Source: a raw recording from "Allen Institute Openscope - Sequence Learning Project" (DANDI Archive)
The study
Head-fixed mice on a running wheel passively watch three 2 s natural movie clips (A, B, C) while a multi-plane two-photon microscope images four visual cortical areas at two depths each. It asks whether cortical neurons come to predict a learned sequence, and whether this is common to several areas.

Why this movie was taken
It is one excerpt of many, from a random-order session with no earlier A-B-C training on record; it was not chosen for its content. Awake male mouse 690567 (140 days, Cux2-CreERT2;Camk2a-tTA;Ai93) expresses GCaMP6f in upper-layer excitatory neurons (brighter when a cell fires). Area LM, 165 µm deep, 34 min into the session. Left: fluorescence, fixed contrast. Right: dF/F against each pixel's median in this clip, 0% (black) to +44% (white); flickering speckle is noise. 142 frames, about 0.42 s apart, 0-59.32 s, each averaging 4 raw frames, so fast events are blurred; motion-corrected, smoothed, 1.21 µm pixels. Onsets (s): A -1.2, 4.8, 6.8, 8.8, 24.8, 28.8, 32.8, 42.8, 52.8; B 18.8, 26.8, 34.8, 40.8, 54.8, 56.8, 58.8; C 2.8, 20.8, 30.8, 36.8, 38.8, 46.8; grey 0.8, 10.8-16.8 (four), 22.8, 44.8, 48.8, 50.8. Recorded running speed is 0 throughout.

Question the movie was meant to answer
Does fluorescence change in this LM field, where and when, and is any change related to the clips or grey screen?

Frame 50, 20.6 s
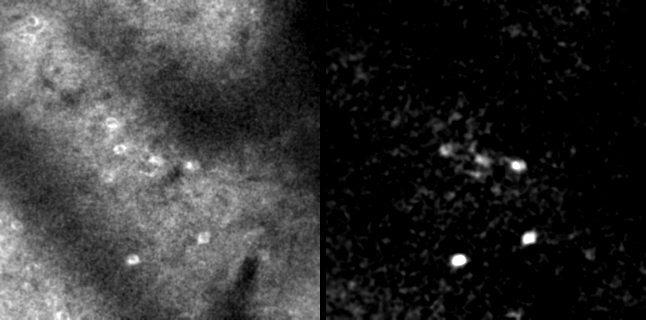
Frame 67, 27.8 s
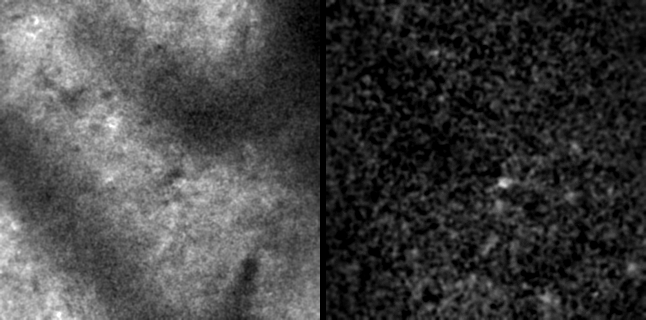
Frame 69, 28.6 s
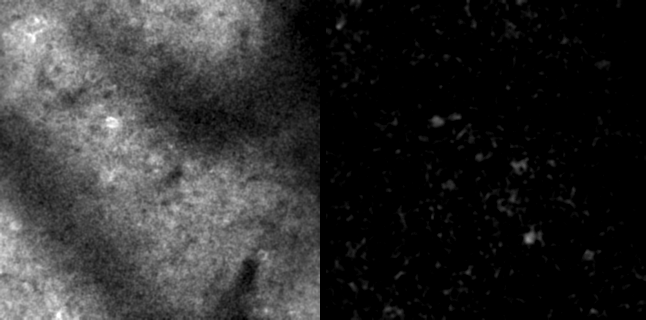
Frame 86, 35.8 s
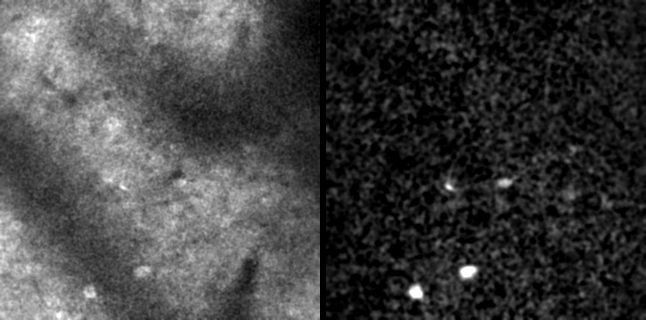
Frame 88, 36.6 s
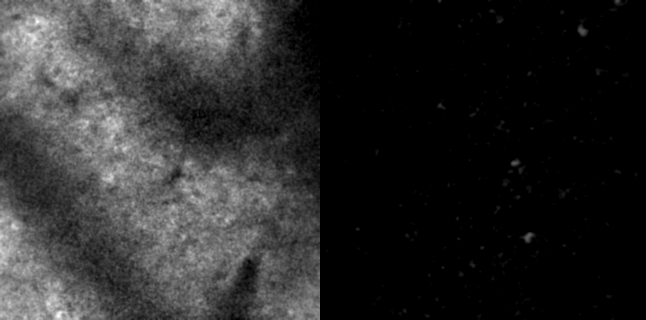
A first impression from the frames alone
Which B cells respond may depend on what preceded B. The late-B pair is strongest at 20.6 s (B after long grey) and 58.5 s (B after B). It is dimmer or partial at 28.6, 36.6 and 56.8 s (B after A) and at 42.5 s (B after C). The mid-B lower-central soma shows the opposite tendency: it is very bright at 35.3-35.8 and 55.5 s, both B after A, and at most a faint spot at 57.6 s, B after B. Because the pair was strong in an immediate B repeat, simple repetition suppression does not explain its earlier decline. Six Bs cannot separate context from chance or state, and the mid-B soma was not strong in the A-then-B at 27.8 s. History-dependent selection before any A-B-C training would be an important baseline for a sequence-learning study.

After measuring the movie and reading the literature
Clip-B cells vary; the cause is untested
Three visual-cortex cells fire at fixed moments of movie clip B with strength that changes from showing to showing, but six showings in one minute cannot tell whether the preceding clip, a preceding grey screen, the animal's state or chance is the cause.

The tests that would decide this cannot be run here: many repeats of each transition into B, with pupil and face. Only six complete Bs exist, three after A and one each after grey, C and B.

What is seen: three of three named LM cells are real and fire at fixed moments of clip B. Motion, focus, saturation and repeated frames do not explain them. The field brightens and dims with B, nearly equally in dim and bright tissue, and is darkest when the late pair fires, which biased the visual ranking. After local background subtraction the pair has one very large response, at the first B after 8 s of grey (0.46 and 0.58). The B-after-B trial called strong gives 0.15 and 0.26, against 0.14 after C (central) and 0.21 after A (lower-right). The mid-B soma is strong in two B-after-A trials and silent in the third.

Does the predecessor matter? In the same field five days later, A always precedes B. The mid-B site responds in 3 of 9 Bs, so its intermittency needs no changing predecessor, although its responses there are small. The pair gives the opposite lesson: central 7 of 9 and lower-right 6 of 9, with all first six present and steady while the mouse ran (CV 0.23 and 0.14, against 0.86 and 0.76 in the main movie). For the pair, steadiness under fixed order fits context, and equally a steady running state; the misses came as running fell.

In the main movie same-predecessor showings are not more alike than others, though clip identity is detected. This test finds three injected context-only cells per transition but not one. The central cell is lowest in all three B-after-A trials, but exact p=0.1; the other two give 0.7. Pair amplitude follows other cells (permutation p=0.022), mostly because of the first B; the rank version is p=0.051, and a shared signal may itself come from the grey.

Of five random-order movies, only the running V1 mouse showed a predecessor effect, mainly grey versus clip; without grey-preceded trials p=0.12.

Adaptation after grey and arousal are both plausible for the large first response; clip identity is not excluded, merely unsupported. Four-frame averaging and uneven sampling alter peak heights but are unlikely to create these events; the one-minute excerpt causes the confounding.

The nearest paper opened, PMC10849505, already separated images by sequence context before training in mouse V1 and raised drift as a cause. Variable gain of movie-locked episodes is also published. Nothing new is demonstrated here. The record does not discuss it and no source paper was found.

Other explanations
1. Grey-to-clip effect, e.g. release from adaptation, for the first B (about 40% as a contributor). For: 4 grey screens precede it; 9 cells >5 sd in the late-B window against 3-6 in later Bs, 5 cells >10 sd against 0; V1 movie grey-versus-clip effect p=0.0045. Against: n=1, and a neighbour cell (132,260) was already active from 12.6 s, so state may have changed.
2. Arousal or other state (about 40% as a contributor). For: shared amplitude; training misses as running fell (pair vs running rho 0.65, p=0.058). Against: main has running 0 throughout and no pupil record.
3. Predecessor clip identity (about 10%). For: central cell's three lowest values are after A (p=0.1); V1 movie p<0.001, p=0.0005 with time gap regressed. Against: V1 p=0.12 without grey-preceded trials; main, other3, other5, other6 p=0.32-0.82; mid-B failed in 1 of 3 B-after-A.
4. Projection, averaging, excerpt. Averaging four raw frames and sampling late B at 1.68-2.0 s alters brief peaks; summed windows keep the same ranking of A against other trials. It cannot plausibly create a 0.46-0.58 event or mid-B's silence. The one-minute excerpt does create the confounding: grey, C and B each precede only one complete B.
5. Focus or motion: rejected.

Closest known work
Nearest: PMC10849505 (passages read). Two-photon imaging in mouse V1 L2/3 with image sequences; cells classed by stimulus selectivity with and without sequence context; on day 0, before training, a decoder separated images in their contexts at about 78% (chance 6.7%), and the authors considered slow drift across blocks. Same: one element compared across contexts before training, with the same confound. Differs: V1, brief images, blocked order. Left as new here: nothing demonstrated; LM with 2 s natural clips in random order is only a setting.
PMC8397750 (passages read): V1 natural-movie responses are precise episodes with variable gain. Same: fixed phase, variable amplitude. Differs: no clip-order manipulation.
PMC8397766 (passages read): V1 movie-response gain correlates with pupil size (r=0.31). Supports state as a rival.
PMC2785877 (passages read): cat V1 responses carry information on the preceding stimulus, over several hundred ms with 100 ms letters, not 2 s clips.
PMC12803279 (passages read): local adaptation and global context in mouse V1 with gratings; not LM or natural clips.
PMC9981605 (abstract only): adaptation and expectation in V1.

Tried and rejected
Drift, duplicates, saturation, focus change: rejected. Direct reading of the dF/F panel: rejected for clip-locked background. Pattern similarity pooled over five random-order movies: difference 0.03, p=0.078, carried by V1. My earlier argument that fixed-order variability matches random-order variability (median CV 0.74, 26 cells, vs 0.83, 5 cells; response probability 0.67 in both) is withdrawn for the pair, which was much steadier in training while running; it holds for mid-B only. Also corrected: late in the training movie it is above-threshold cell-frames, not cells, that fall (88 to 24-32 per 6 s); image correlation does not fall. Mid-B's training responses are small (0.09-0.17 against 0.41-0.54 in main), so its match is less secure.

